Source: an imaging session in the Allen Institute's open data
# When a mouse sits through a change, the inhibitory cells of its visual cortex ring

About 33 minutes into an early training session, a mouse gave up. Until then she had licked for water when the stripes on a screen changed orientation. For the rest of the hour she let nearly every change pass.

The inhibitory neurons of her primary visual cortex went on responding to each change about as strongly as before. What differed was the aftermath. About a second after an ignored change, the network often broke into a short oscillation at four cycles per second, during which one set of interneurons rose and another fell. This ringing seems to have depended more on keeping still than on giving up. While she was working, the same network had been dominated by something else: her own impatient licks, each of which stirred it as much as a change on the screen.

## The circuit and the task

Cortical interneurons release GABA and control when their excitatory neighbours can fire. From other work, parvalbumin cells mainly inhibit cell bodies, somatostatin cells inhibit dendrites, and VIP cells mainly inhibit other interneurons. Neurogliaform cells spread slower inhibition, especially near the surface. Here all these classes carried the same calcium indicator, jGCaMP8s, so any class name given to a recorded cell is a guess.

The recording followed 582 cell bodies in a column 400 µm wide, at eight depths from 40 to 320 µm, about eleven times a second. It also captured the neuropil, the mesh of labelled axons and dendrites between the cells. Activity is given as ΔF/F, the percentage rise in fluorescence above baseline.

The mouse, a three-month-old female, was head-fixed on a wheel in the first stage of a change-detection task (Groblewski et al., 2020). A stationary grating stayed on the screen and turned by 90° at unpredictable times, 266 times in all. Twenty changes came with a free drop of water. The rest were tests, in which a lick within a second earned water. A premature lick restarted the wait, so one grating could stand for more than a minute and a half.

While working she answered 63 of 85 test changes (74%), with a median delay of 0.55 s. She also guessed constantly, in bouts about 4 s apart, spoiling 82% of trials. That rhythm alone would have caught about 41% of the changes, so she was using the screen but had not learned to wait. After quitting she answered 3 of 161 changes and did not lick within 5 s of 10 of 15 free drops, which suggests she was sated. She never ran, though she often rocked the wheel. No pupil or eye measurements were available, so arousal can only be inferred.

## 1. The first response is much the same whether or not the mouse answers

A change promptly excited 485 cells (83%) and suppressed 18. The neuropil rose within a tenth of a second at every depth. The mean response was 7–8% ΔF/F in the upper 160 µm and 15% at 320 µm, as expected if the deepest cells lie nearest the main thalamic input.

Between 0.1 and 0.3 s after the change, the population rose by 10.6% when she answered, 9.0% when she missed while working, and 9.5% after she had quit. On slow answers, where movement had little chance to intrude, it rose by 8.0%. Much the same cells responded on slow answers and ignored changes (correlation across cells, 0.90).

The visual signal therefore still reached these interneurons when the mouse no longer acted on it. The failure to answer probably arose further along, although the excitatory cells that carry the signal onward were not recorded.

## 2. Changes that the mouse sits through set off a delayed 4 Hz rhythm

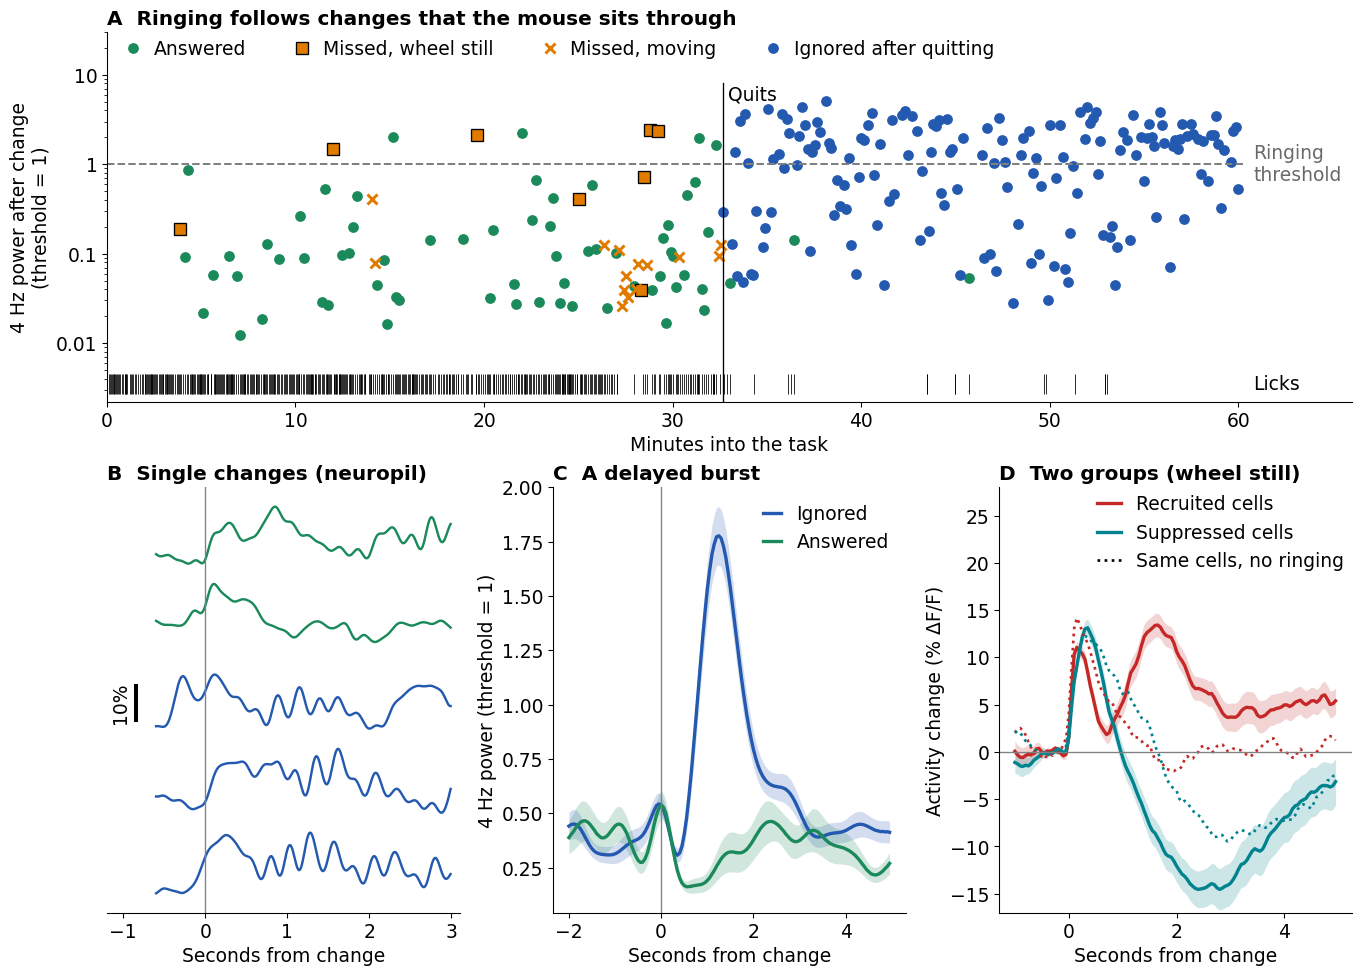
After an ignored change, the first response subsided and the network then often began to pulse at 3.9 Hz (panels B and C). The rhythm was strongest from 0.8 to 1.8 s after the change, a span of about four cycles. All eight depths pulsed nearly in step.

Call a change "ringing" if the 4 Hz power that followed it in the neuropil exceeded a level reached only 5% of the time while the mouse worked. Then 92 of 158 ignored changes rang (58%), against 4 of 63 answered changes (6%) and 4 of 22 misses during work (panel A). The change was the trigger: only 8% of the ignored changes had ringing just beforehand. All four gratings in the task could set it off.

The rhythm was also present in the cell bodies, where 46% of ignored and 10% of answered changes rang. Body movement does not produce it, since 84 of 134 ignored changes rang with the wheel still. The depths were sampled at staggered moments, which confirms that it is not a faster rhythm misread by a slow microscope.

Visually evoked 3–5 Hz oscillations are known from electrical recordings in awake mice, where they reduce the responsiveness of cortical neurons (Einstein et al., 2017). They have been tied to the loop between thalamus and cortex and likened to the human alpha rhythm (Nestvogel and McCormick, 2022). The ringing here is probably the same phenomenon. A plausible mechanism is that the change delivers a kick to that loop, which reverberates unless arousal or movement holds it steady.

The working cortex seems to have been nearly as ready to ring. Of the misses during work, 4 of the 8 with the wheel still rang, against none of the 14 with movement. In still moments between changes, the network rang spontaneously 9% of the time during work and 12% afterwards, and 4 Hz power was only about 25% higher after quitting. Every answer came with a jerk of the wheel, so moving and licking probably cut the rhythm off. The still misses are few, however, and satiety or growing familiarity with the gratings may also have contributed.

## 3. Some interneurons rise with the rhythm and others fall

Ringing came with a shift in the balance among the cells. In 106 of them (18%), activity grew with the strength of the rhythm. In others it fell. Their number is uncertain, from a few dozen to a few hundred, because many cells also follow the restlessness that opposes ringing. Here "suppressed" means the 90 that fell most consistently.

Both groups began with a similar visual response and then parted, even with the wheel still (panel D above). The recruited cells produced a second wave, peaking at 1.7 s, that was at least as large as their response to the change itself. Between 1 and 2.2 s they stood 11% ΔF/F above their starting level when the network rang, and at zero when it did not. The suppressed cells stood 8% below their starting level with ringing and 1% above without it. They sank after a change in either case, but sooner and further with ringing. These values come from trials that played no part in choosing the cells.

The division appears to be a stable property of the cells. Spontaneous ringing between changes sorted them the same way (correlation 0.85). It was not stray light from the surroundings, because the recruited cells brightened at least five times as much as the neuropil around them. They occurred at every depth but were commoner in the upper 200 µm, at 23% of cells against 13% deeper down.

Bugeon et al. (2022) found that interneuron subtypes in this area lie along a genetic axis. Those at one end fire most in resting, oscillating states and express more inhibitory receptors for acetylcholine. Those at the other end fire most during arousal. The recruited cells may belong to the resting end: the restless episodes described below raised them by only 16 points of ΔF/F, against 34 for the average cell. The suppressed cells rose by about 40, too near the average to place them at the other end. Whatever their identity, the balance between the groups can tip within two seconds of a single visual event.

## 4. A guess moves the network as much as a real change

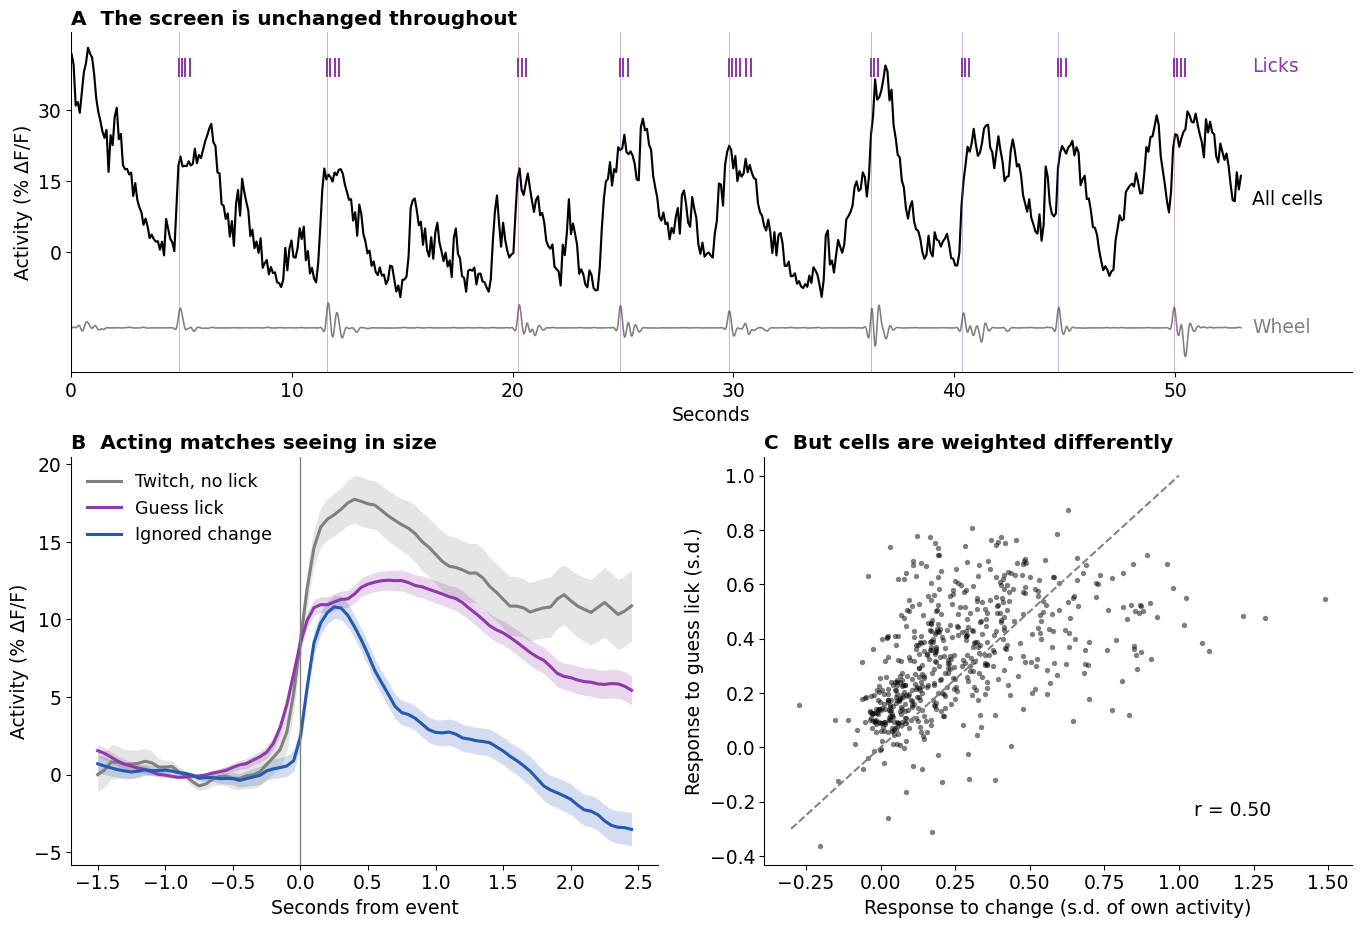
While the mouse worked, the population rose and fell with her guessing, even though the screen stayed the same (panel A). Across 296 guesses well separated from any change, 551 cells (95%) were excited. The mean rise over 0.6 s was 10.9% ΔF/F, compared with 8.7% for an ignored change (panel B).

The rise began before the tongue arrived. It was visible about 0.2 s before contact and 60% complete at contact. This lead need not reflect a decision. In 97% of guesses the mouse also jerked the wheel, starting about 0.1 s before the lick, and her face may have moved earlier still. Moreover, 43 wheel twitches with no lick, nearly all after she had quit, produced an even larger rise of 15% in much the same cells (correlation 0.79). The signal seems to accompany starting to move in general. Displacement of the tissue is an unlikely cause, as it should brighten some cells and dim others, whereas almost all brightened and the rise outlasted the jerk.

Activity also sagged for a couple of seconds before each guess, which looks like preparation. It is better explained as decay from the previous bout. At equal times since the last lick, the population's level did not predict whether another was imminent (0.46 on a scale where 0.5 is chance and 1 is perfect).

Nor did a guess look like an imagined change. Cells' responses to the two events correlated at only 0.50 (panel C), although each pattern repeated at 0.96 or better. On held-out events the pattern across cells separated guesses from real changes almost perfectly (0.99 on the same scale), while the population average barely could (0.60).

The likely source is a motor or arousal input that reaches nearly all interneurons, with different weights from the visual input. Eye movements could contribute, since they shift the stripes on the retina and also send a non-visual signal to this cortex (Miura and Scanziani, 2022).

## 5. Misses during work tend to come when inhibitory activity is high

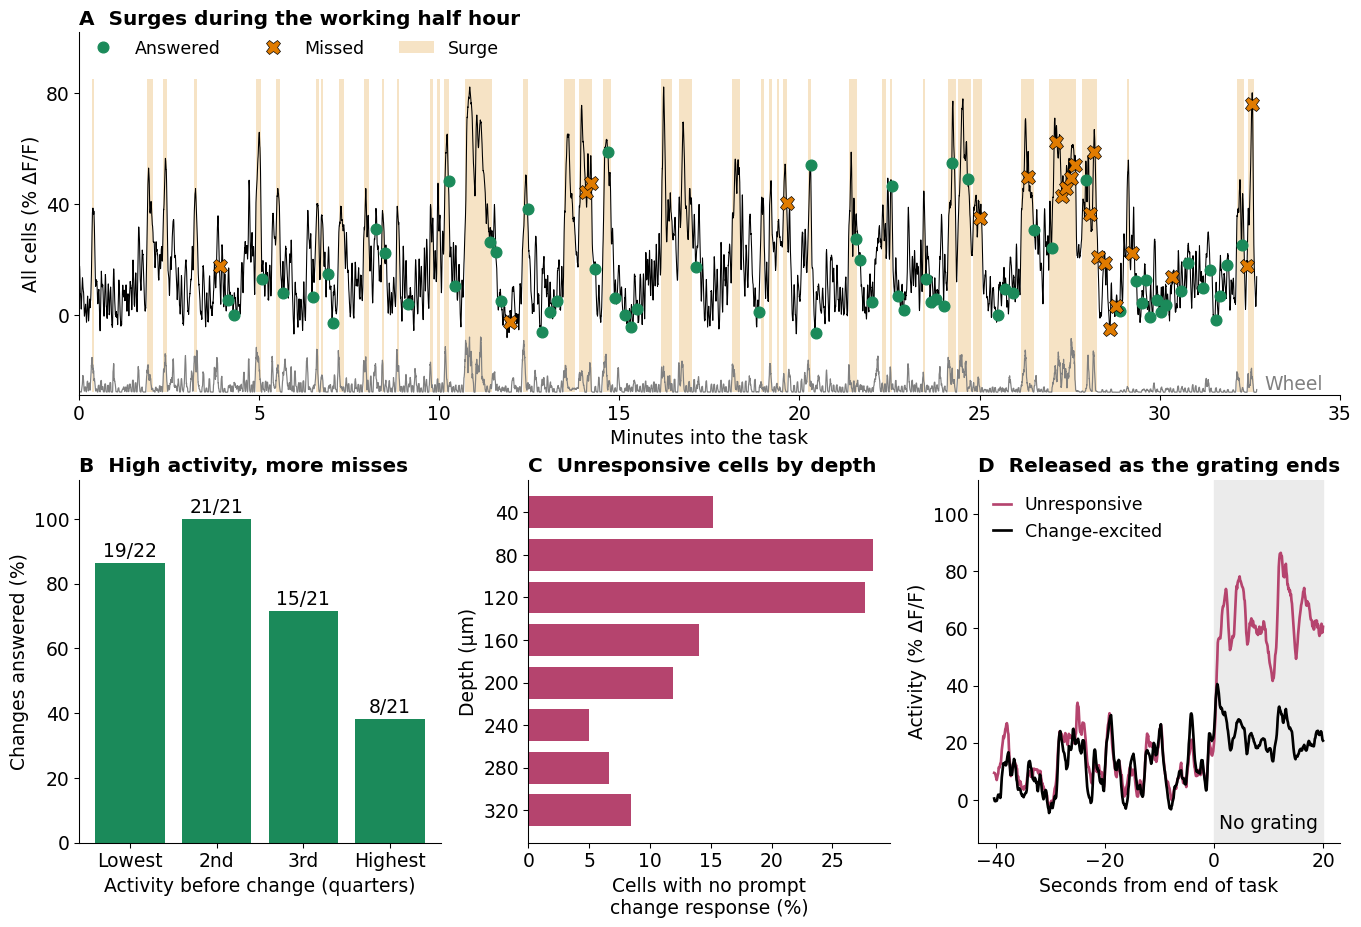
On a slower scale, the network passed through 63 surges, in which mean activity stayed above 30% ΔF/F for at least 3 s (panel A). They lasted a median of 7.6 s and up to 45 s, filled 19% of the session, and raised 90% of the cells. About nine in ten included rocking of the wheel, against two-thirds of comparable stretches, so they probably mark restless arousal. They also opposed the rhythm: after quitting, 4 Hz power during surges was about a third of its level outside them.

When activity just before a change was in its highest quarter, the working mouse answered 8 of 21 changes (38%). Otherwise she answered 55 of 64 (86%; panel B). Half the misses fell in one two-minute lapse, but prior activity separated misses from answers equally well with and without that stretch (0.76 and 0.77, with 0.5 as chance). Higher activity also tended to precede slower answers (rank correlation 0.2–0.3).

This does not show that inhibition blinded her. The first visual response was intact on these misses. Once wheel movement and time in the session were allowed for, activity no longer predicted the outcome reliably (0.58). The surge and the miss may both follow from the mouse being busy with something else.

There were thus two kinds of failure. Misses during work started from a mean activity of 34% ΔF/F, mostly came with movement, and seldom rang. Ignored changes after quitting started from 16%, close to the 13% of answered changes, and rang more often than not. Mice are known to disengage at both high and low arousal (Hulsey et al., 2024). The first kind fits the high end, but the second could reflect lost thirst as easily as low arousal.

## 6. Cells that overlook the change are among the most active in other ways

Seventy-nine cells (14%) had no prompt response to the change. They made up 28% of the cells at 80–120 µm but 7% at 240 µm and below (panel C above). Their bodies were slightly smaller, 12.4 µm across against 14.0 µm, partly because of their depth.

These cells were far from silent. Seventy-six of them joined the surges, and the group rose by 58 points of ΔF/F, twice as much as the change-excited cells. They also dipped by about 8 points some three seconds after a change, and nearly two-thirds held a lasting preference among the gratings.

When the grating was removed at the end of the task, presumably leaving a blank screen, the 79 cells jumped from 15% to 64% ΔF/F and stayed high for the remaining 20 s, with the wheel almost still (panel D). Change-excited cells went only from 12% to 22%. The grating's first appearance had brought a smaller shift the other way, from 22% to 3%, while change-excited cells fell from 13% to 6%. Each event happened once, so changes in arousal could have contributed. But the simplest reading is that the grating had been holding these cells down.

Their depth, size and link to restlessness suggest VIP cells, which in other work favour weak stimuli and are suppressed by strong ones (Millman et al., 2020). If so, a standing grating may restrain them through somatostatin cells, and a task that swaps one strong grating for another would hide much of their visual sensitivity.

## 7. Interneurons keep reporting a motionless grating, and more than its orientation

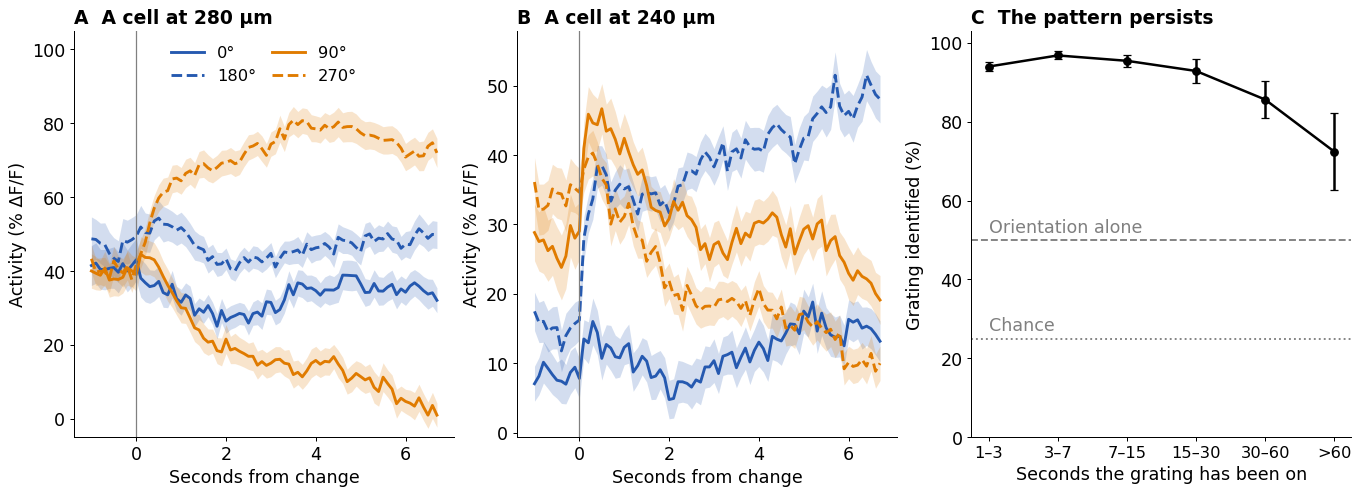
One might expect cortex to lose track of a pattern that never moves. Yet 3.5 to 6.5 s after a change, 439 cells (75%) held different levels of activity for different gratings. In some, the difference kept growing for seconds (panels A and B show two clear examples).

The four gratings formed two pairs, 0° with 180° and 90° with 270°. The members of a pair share an orientation and, by the published design of the task, presumably differ by swapping black and white stripes. In all, 415 cells (71%) distinguished the members of at least one pair, against at most 15 when the labels were shifted in time. On average, two such twins were about as different as two perpendicular gratings (0.57 and 0.59 standard deviations per cell), but the 90° and 270° twins differed twice as much as the other pair. Of 365 cells that told those two apart, 325 preferred 270°, and the population averaged 21% ΔF/F for it against 11% for 90°.

One second of population activity identified which of the four gratings was showing with 97% accuracy at 3–7 s, on held-out trials (panel C). Accuracy was 93% at 15–30 s and 85% for the 20 gratings that lasted beyond 30 s, falling to about three-quarters after a minute. Nearly all the late errors confused twins, and orientation remained 98% correct. Sets of 45 cells reached 74% at 40 µm and over 90% at 240–320 µm. The neuropil carried the information too, but removing its contribution left the cells' accuracy unchanged.

The code was no worse for being ignored. Accuracy was 92% while the mouse worked and 99% after she quit, and it survived spontaneous ringing.

A likely explanation is that the whole column views one small part of the screen. Swapping the stripes then changes whether its inputs see light or dark, and interneurons that pool those inputs inherit the difference, which would explain their shared preference for one twin. Small eye movements could keep refreshing the response, and larger gaze shifts could explain why twins were eventually confused. These ideas are untested here.

## What this session suggests

In this one mouse, inhibitory activity had a dependable visual part: a brief response to each change and a lasting pattern for the grating on view. Her behaviour went with much of the rest. Starting to move recruited almost every cell, restlessness favoured cells that overlooked the change, and a change that she sat through often set the network ringing.

The mean level of inhibitory activity was therefore a poor guide to what she had seen. Most of the information lay in which cells were active. The ringing came about a second after the change, too late to have caused her failure to answer, and may simply be what this circuit does when no movement follows.

